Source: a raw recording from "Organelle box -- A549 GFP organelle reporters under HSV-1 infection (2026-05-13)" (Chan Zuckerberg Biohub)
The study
Live A549 human lung adenocarcinoma cells, each well carrying one of eight GFP-tagged organelle markers, are imaged with or without mCherry-tagged herpes simplex virus 1 (HSV-1) at MOI 3.

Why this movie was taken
It is one of 15 infected fields with the COG8 marker; nine uninfected fields (well D3) are the control. The collection is a survey of organelle markers during infection, and this field was not chosen for what it shows. Four panels show the same field: top left, GFP-COG8 (Golgi apparatus marker), the archive's maximum projection, which may not span the full cell depth; top right, label-free phase reconstructed from brightfield, one plane; bottom left, viral mCherry, which reports infected cells, one plane; bottom right, Hoechst (DNA), one plane. Spinning-disk confocal, 0.352 µm per pixel. Only 8 frames, at 0, 3, 6, 9, 12, 15, 18 and 21 h after virus was added, so cells can move, divide or detach unseen between frames. Contrast is fixed, fluorescence has gamma 0.7, and the brightest parts can saturate. Bleaching, drift and focus are not corrected. Fields of one well may overlap and are not independent replicates.

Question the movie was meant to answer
Do the GFP-COG8 signal, cell shape, nuclear DNA stain and viral mCherry change over 21 h after virus addition, and if so when and in which cells?

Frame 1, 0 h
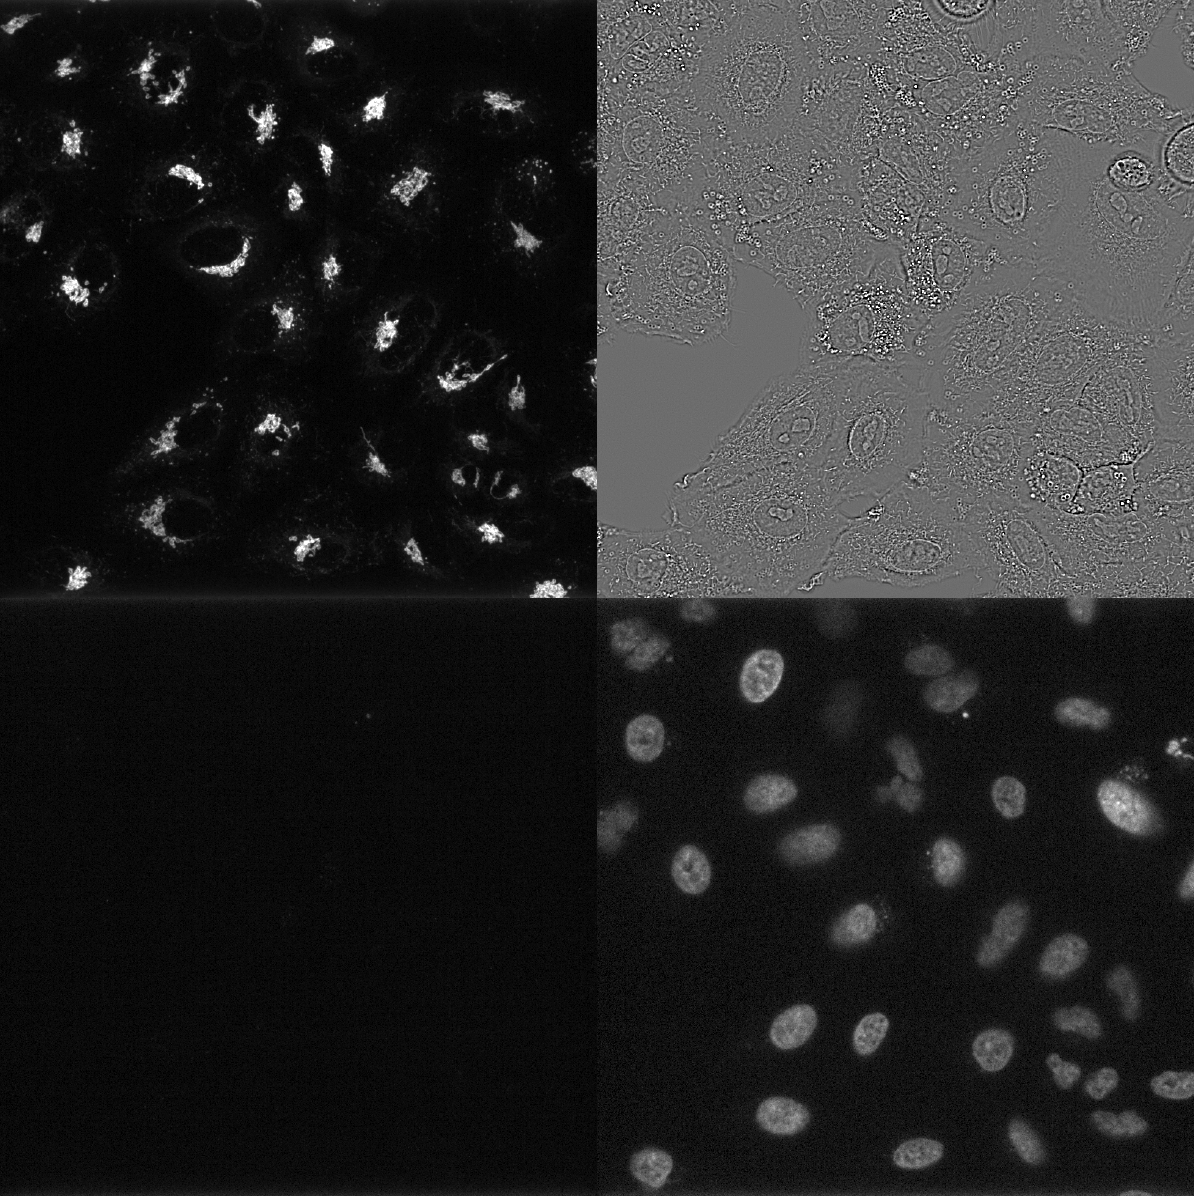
These A549 lung epithelial cells still hold an intact Golgi, the organelle of their secretory pathway, with no detectable viral gene expression yet. COG8 belongs to the COG complex, which tethers vesicles carrying enzymes back between Golgi cisternae, so GFP-COG8 marks where that recycling machinery sits. In most cells it forms one compact, knotted patch beside the nucleus, as expected of a Golgi ribbon gathered by microtubules near the centrosome. In a few it curves along the nuclear edge or breaks into looser pieces, so some variation precedes infection.

HSV-1 delivers its DNA to the nucleus, replicates there, and in other work acquires its final envelope from trans-Golgi or endosomal membranes, often with Golgi dispersal and displaced host chromatin. The experiment asks whether and when these cells follow that course.

Viral mCherry is at background apart from a couple of specks too sparse to identify as virus, which fits cells just exposed. Most cells are flat and spread around an open gap, with oval, textured Hoechst-stained nuclei and visible nucleoli. The large round cell at the right edge carries brightly condensed, irregular DNA and scattered COG8 puncta, so it is probably in mitosis with its Golgi dismantled; the smaller round body beside it, with faint granular DNA, may be dying. Rounding, COG8 scattering and lobed nuclei therefore cannot by themselves be credited to infection later. Two small, granular neighbours may be recent daughters.

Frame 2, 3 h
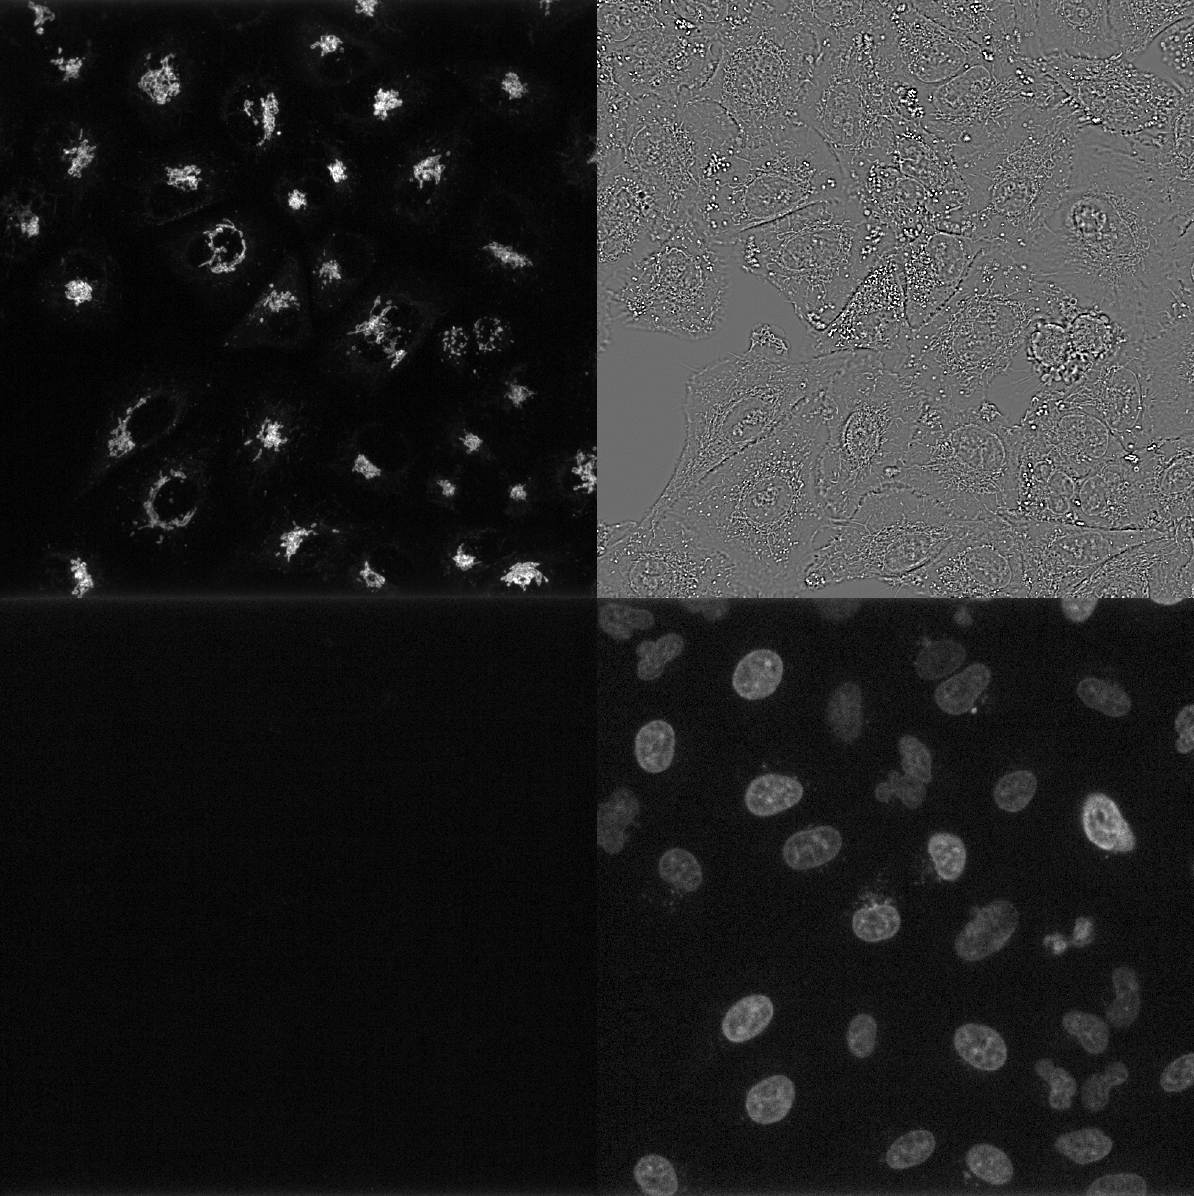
The cells are still running a largely ordinary Golgi and cell cycle, with no viral mCherry above background. That does not rule out entry or early viral expression below detection, since a reporter must accumulate and mature. They are also still spreading: the open gap has shrunk from about 12% to 6% of the field, the same direction as in uninfected fields, so adhesion and migration are not yet impaired.

The clearest event is a probable division. Where one oval nucleus lay on the right side of the field, two rounded, touching, blebbing cells now hold small, compact DNA masses, and GFP-COG8 is scattered as puncta in each. Mitotic cells normally dismantle the Golgi ribbon so both daughters inherit it, so this fragmentation needs no virus. Apoptosis would be the alternative, and the next frame should help decide. At the right edge, the round cell with condensed DNA has given way to flat cytoplasm with an uncondensed, lobed nucleus and gathered COG8, as expected after mitotic exit.

The two granular neighbours seen at 0 h have flattened, with lobed nuclei and compact Golgi patches, which supports their being recent daughters.

Elsewhere the Golgi stays juxtanuclear. In a few cells it has loosened or now loops around the nucleus, within the variety already present at 0 h. Chromatin texture looks crisper, but a focus change could explain that.

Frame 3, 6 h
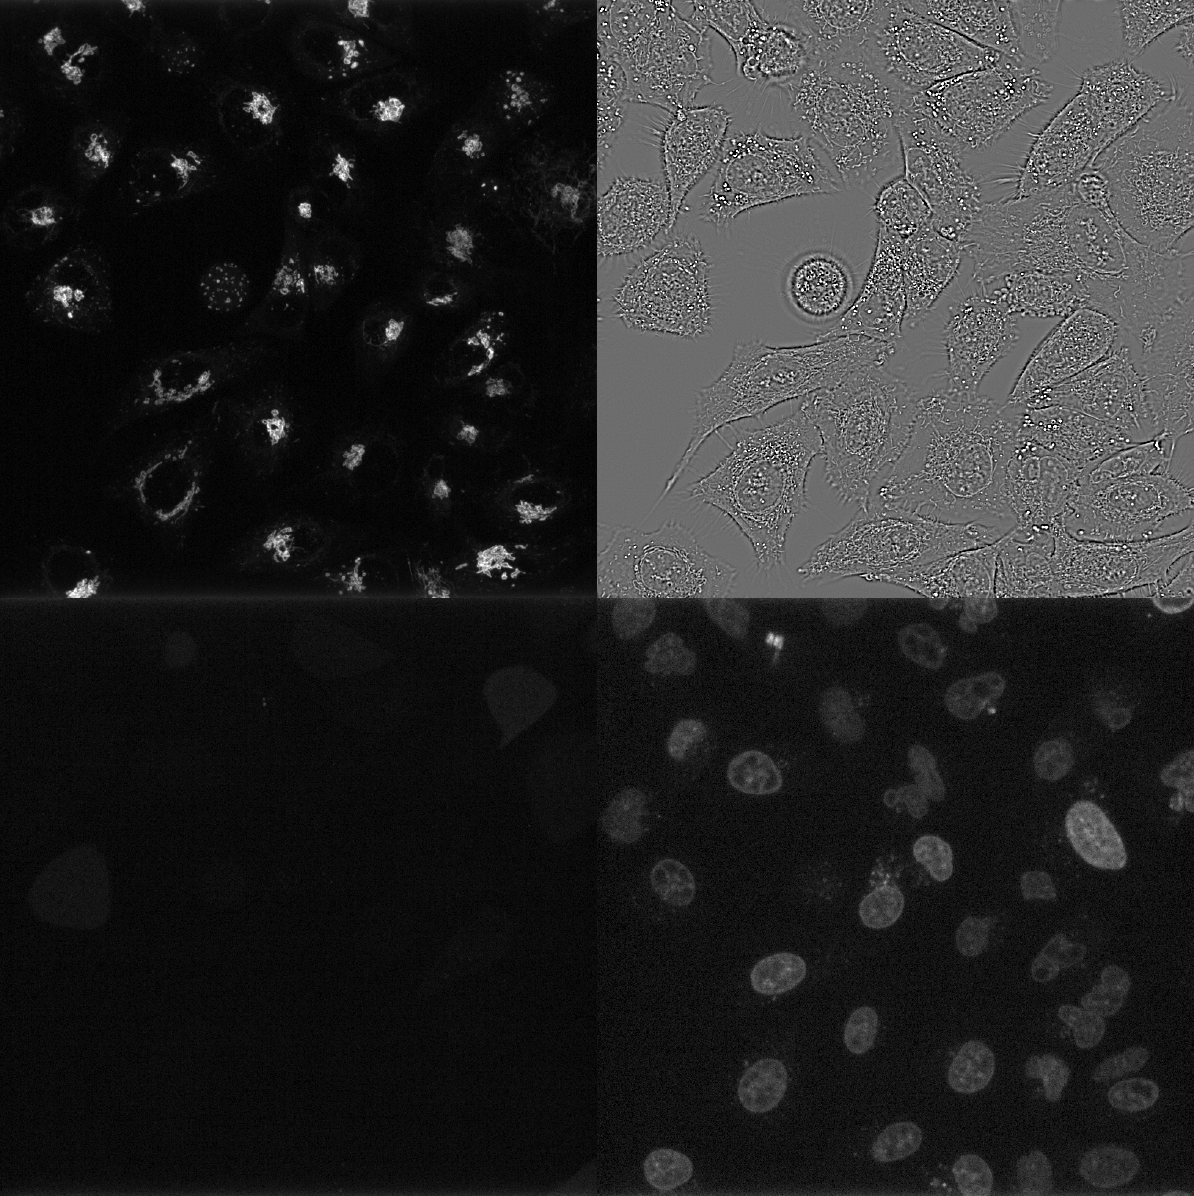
Viral gene expression has now become detectable. Faint mCherry fills a few cells while most stay at background, so infection is running at different speeds or has not taken hold everywhere.

Golgi responses differ. The mCherry-positive cell near the upper right has exchanged its compact COG8 patch for separate rounded bodies beside a dim nucleus; the one at the left keeps a juxtanuclear mass with extra puncta. The first probably shows early virus-linked Golgi fragmentation. In the left cell and another faintly positive one near the top, Hoechst-stained DNA lies more at the nuclear rim around darker areas, compatible with growing viral replication compartments, though focus or nucleoli could contribute.

Two cells that were flat have rounded with COG8 scattered in puncta. Mitosis, infection or death could explain each; the upper one has very compact DNA and faint mCherry.

The pair rounded at 3 h has gone, and small flat cells with gathered Golgi lie nearby, favouring division over apoptosis. Neighbours have retracted, widening gaps and leaving thin edge fibres.

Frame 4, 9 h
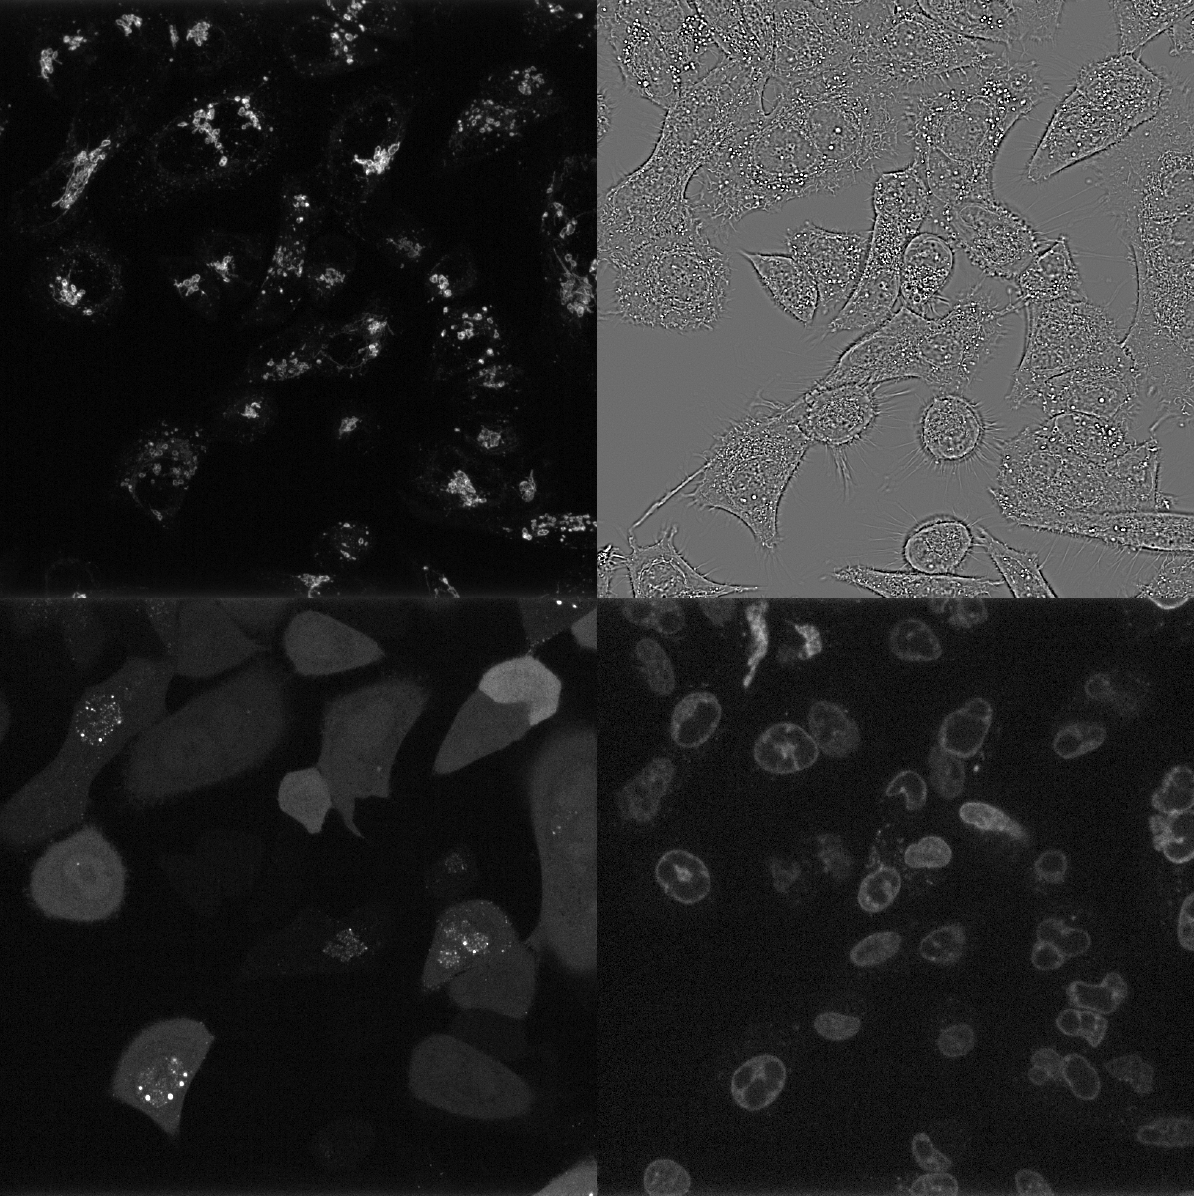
Viral gene expression has spread sharply: mCherry now covers about half the field, from a tenth at 6 h, still at very unequal levels, so infections remain out of step. In several cells, including the lower-left one, mCherry also forms puncta over the Hoechst-stained nucleus. If the tag is on a structural protein, these are probably assembly sites, but its identity is not given.

Many nuclei have pushed DNA to the rim, often leaving a dense central remnant between dark areas. This strengthens the case for viral replication compartments excluding host chromatin, known from other HSV-1 work [PMC5378911].

Golgi breakdown is advancing but uneven. The lower-left cell and a punctate one at the right have scattered COG8 into small rings and vesicles, while a diffusely positive lower-right cell keeps a compact patch, so mCherry level does not predict dispersal.

Some cells may have begun to fuse. Two upper-middle nuclei that lay in separate cells at 6 h now touch inside one evenly mCherry-filled outline, and the cell to its right also holds two nuclei; overlap or a missed division could still explain either.

The cell rounded in the gap at 6 h is replaced by two small neighbours with gathered COG8, favouring mitosis. Near the upper cell that was rounded, condensed and faintly mCherry-positive, there are now two bright, misshapen DNA masses with separate COG8 patches, so it too probably divided, perhaps abnormally. Other, newly rounded cells have retraction fibres, little mCherry and mostly uncondensed nuclei, making mitosis less likely there; the cause of rounding is unclear.

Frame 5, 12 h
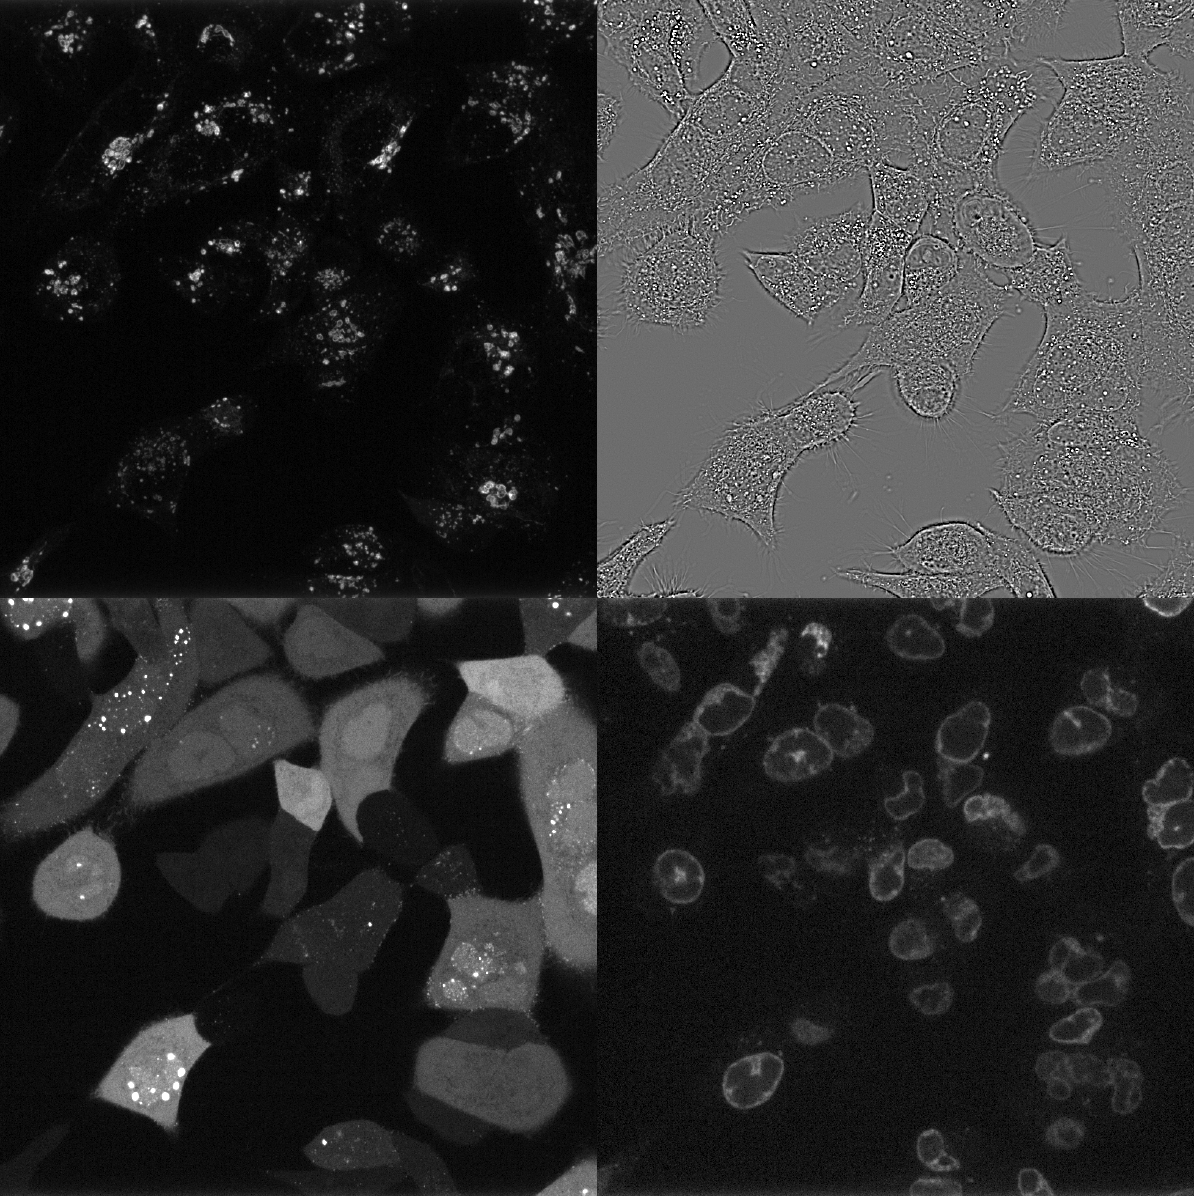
Viral gene expression has now reached nearly every cell, and some infected cells are merging. At the right, a cell with nuclear mCherry puncta and its diffusely positive neighbour had a visible boundary at 9 h; they now share one evenly filled cytoplasm around a cluster of four nuclear profiles. The lower-right cell has likewise widened to enclose a nucleus that lay outside its mCherry outline. Viral glycoproteins on the cell surface can fuse neighbours [PMC8472851], so fusion is the likelier reading, with overlap in one plane as the alternative. One small cell against the central cell stays at background mCherry, with uniform, uncondensed DNA.

In the central cell, the mCherry puncta that filled the nucleus at 9 h have largely given way to fine puncta in the cytoplasm and at the margin; the upper-left cell makes the same shift, while the merged cell shows edge puncta and keeps nuclear ones. If the tag marks particles, this is probably egress from nucleus to surface, though one plane cannot prove transport.

More nuclei are hollow. The lower-left one has lost most of its central partition, as expected if replication compartments merge and press host chromatin outward.

Large gathered patches hold about 38% of the COG8-marked area, down from 69% at 9 h: the Golgi is now rings and scattered vesicles in most cells, including the lower-right one. A strongly mCherry-positive upper-middle cell still holds an elongated patch, so timing remains cell-specific.

Two cells rounded at 9 h have partly flattened, arguing against early death; another stays round against the central cell.

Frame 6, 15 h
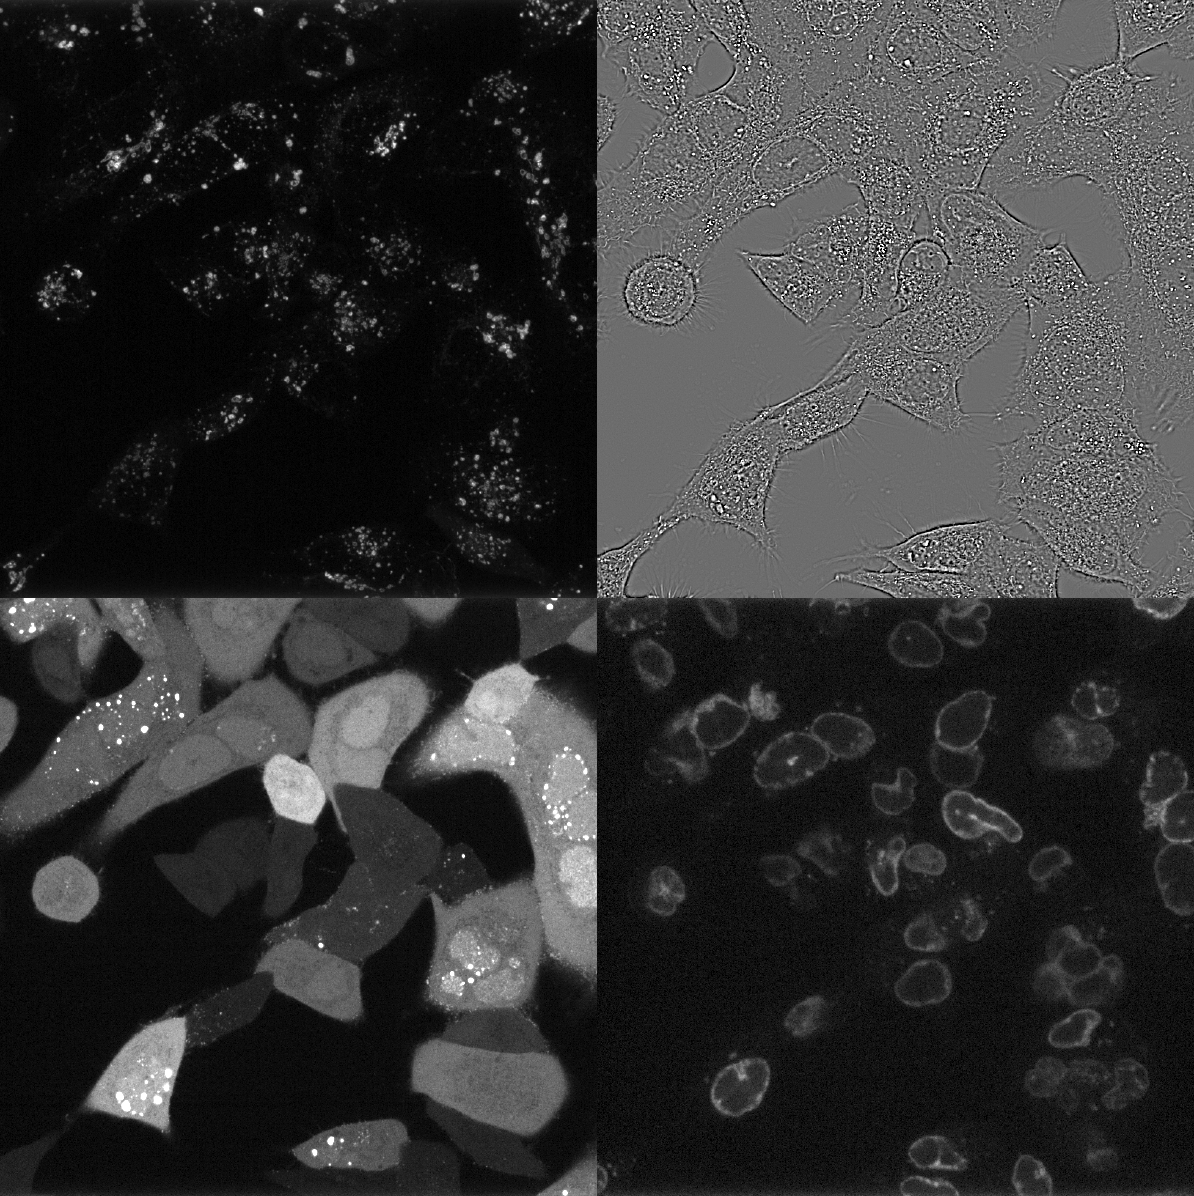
Infection is now in a late, uneven phase: viral expression keeps building, nuclei keep hollowing out, and another pair of cells has probably fused. The dim cell beneath the bright upper-right one had its own mCherry outline and phase edge at 12 h, with a dark seam against the large right-edge cell; now a single, evenly mCherry-filled cytoplasm runs from one to the other and surrounds all their nuclei. Mixing to a common level across a vanished border is what fusion predicts. The bright cell above touches both yet stays separate, so contact alone does not merge cells.

Shape changes in both directions. The cell that was round against the central cell has flattened, its mCherry brighter and its nucleus broader and rimmed with DNA. A dim neighbour above has also spread, its lumpy nucleus becoming smooth and hollow. Rounding was therefore reversible in both, and weak mCherry does not mean an unaffected nucleus.

By contrast, the isolated left cell has pulled in to a sphere trailing retraction fibres, and the bright upper-right cell has contracted. The left cell's nucleus is smaller, without a mitotic plate, so loss of adhesion late in infection is more likely than division, though early death remains possible.

Golgi fragmentation advances: the lower-right cell's COG8 rings have become widely scattered puncta, and the upper-middle holdout patch is now granular but still gathered. Within the fused cell at the right edge, mCherry bodies ring nuclei, possibly viral protein collecting in juxtanuclear cytoplasm.

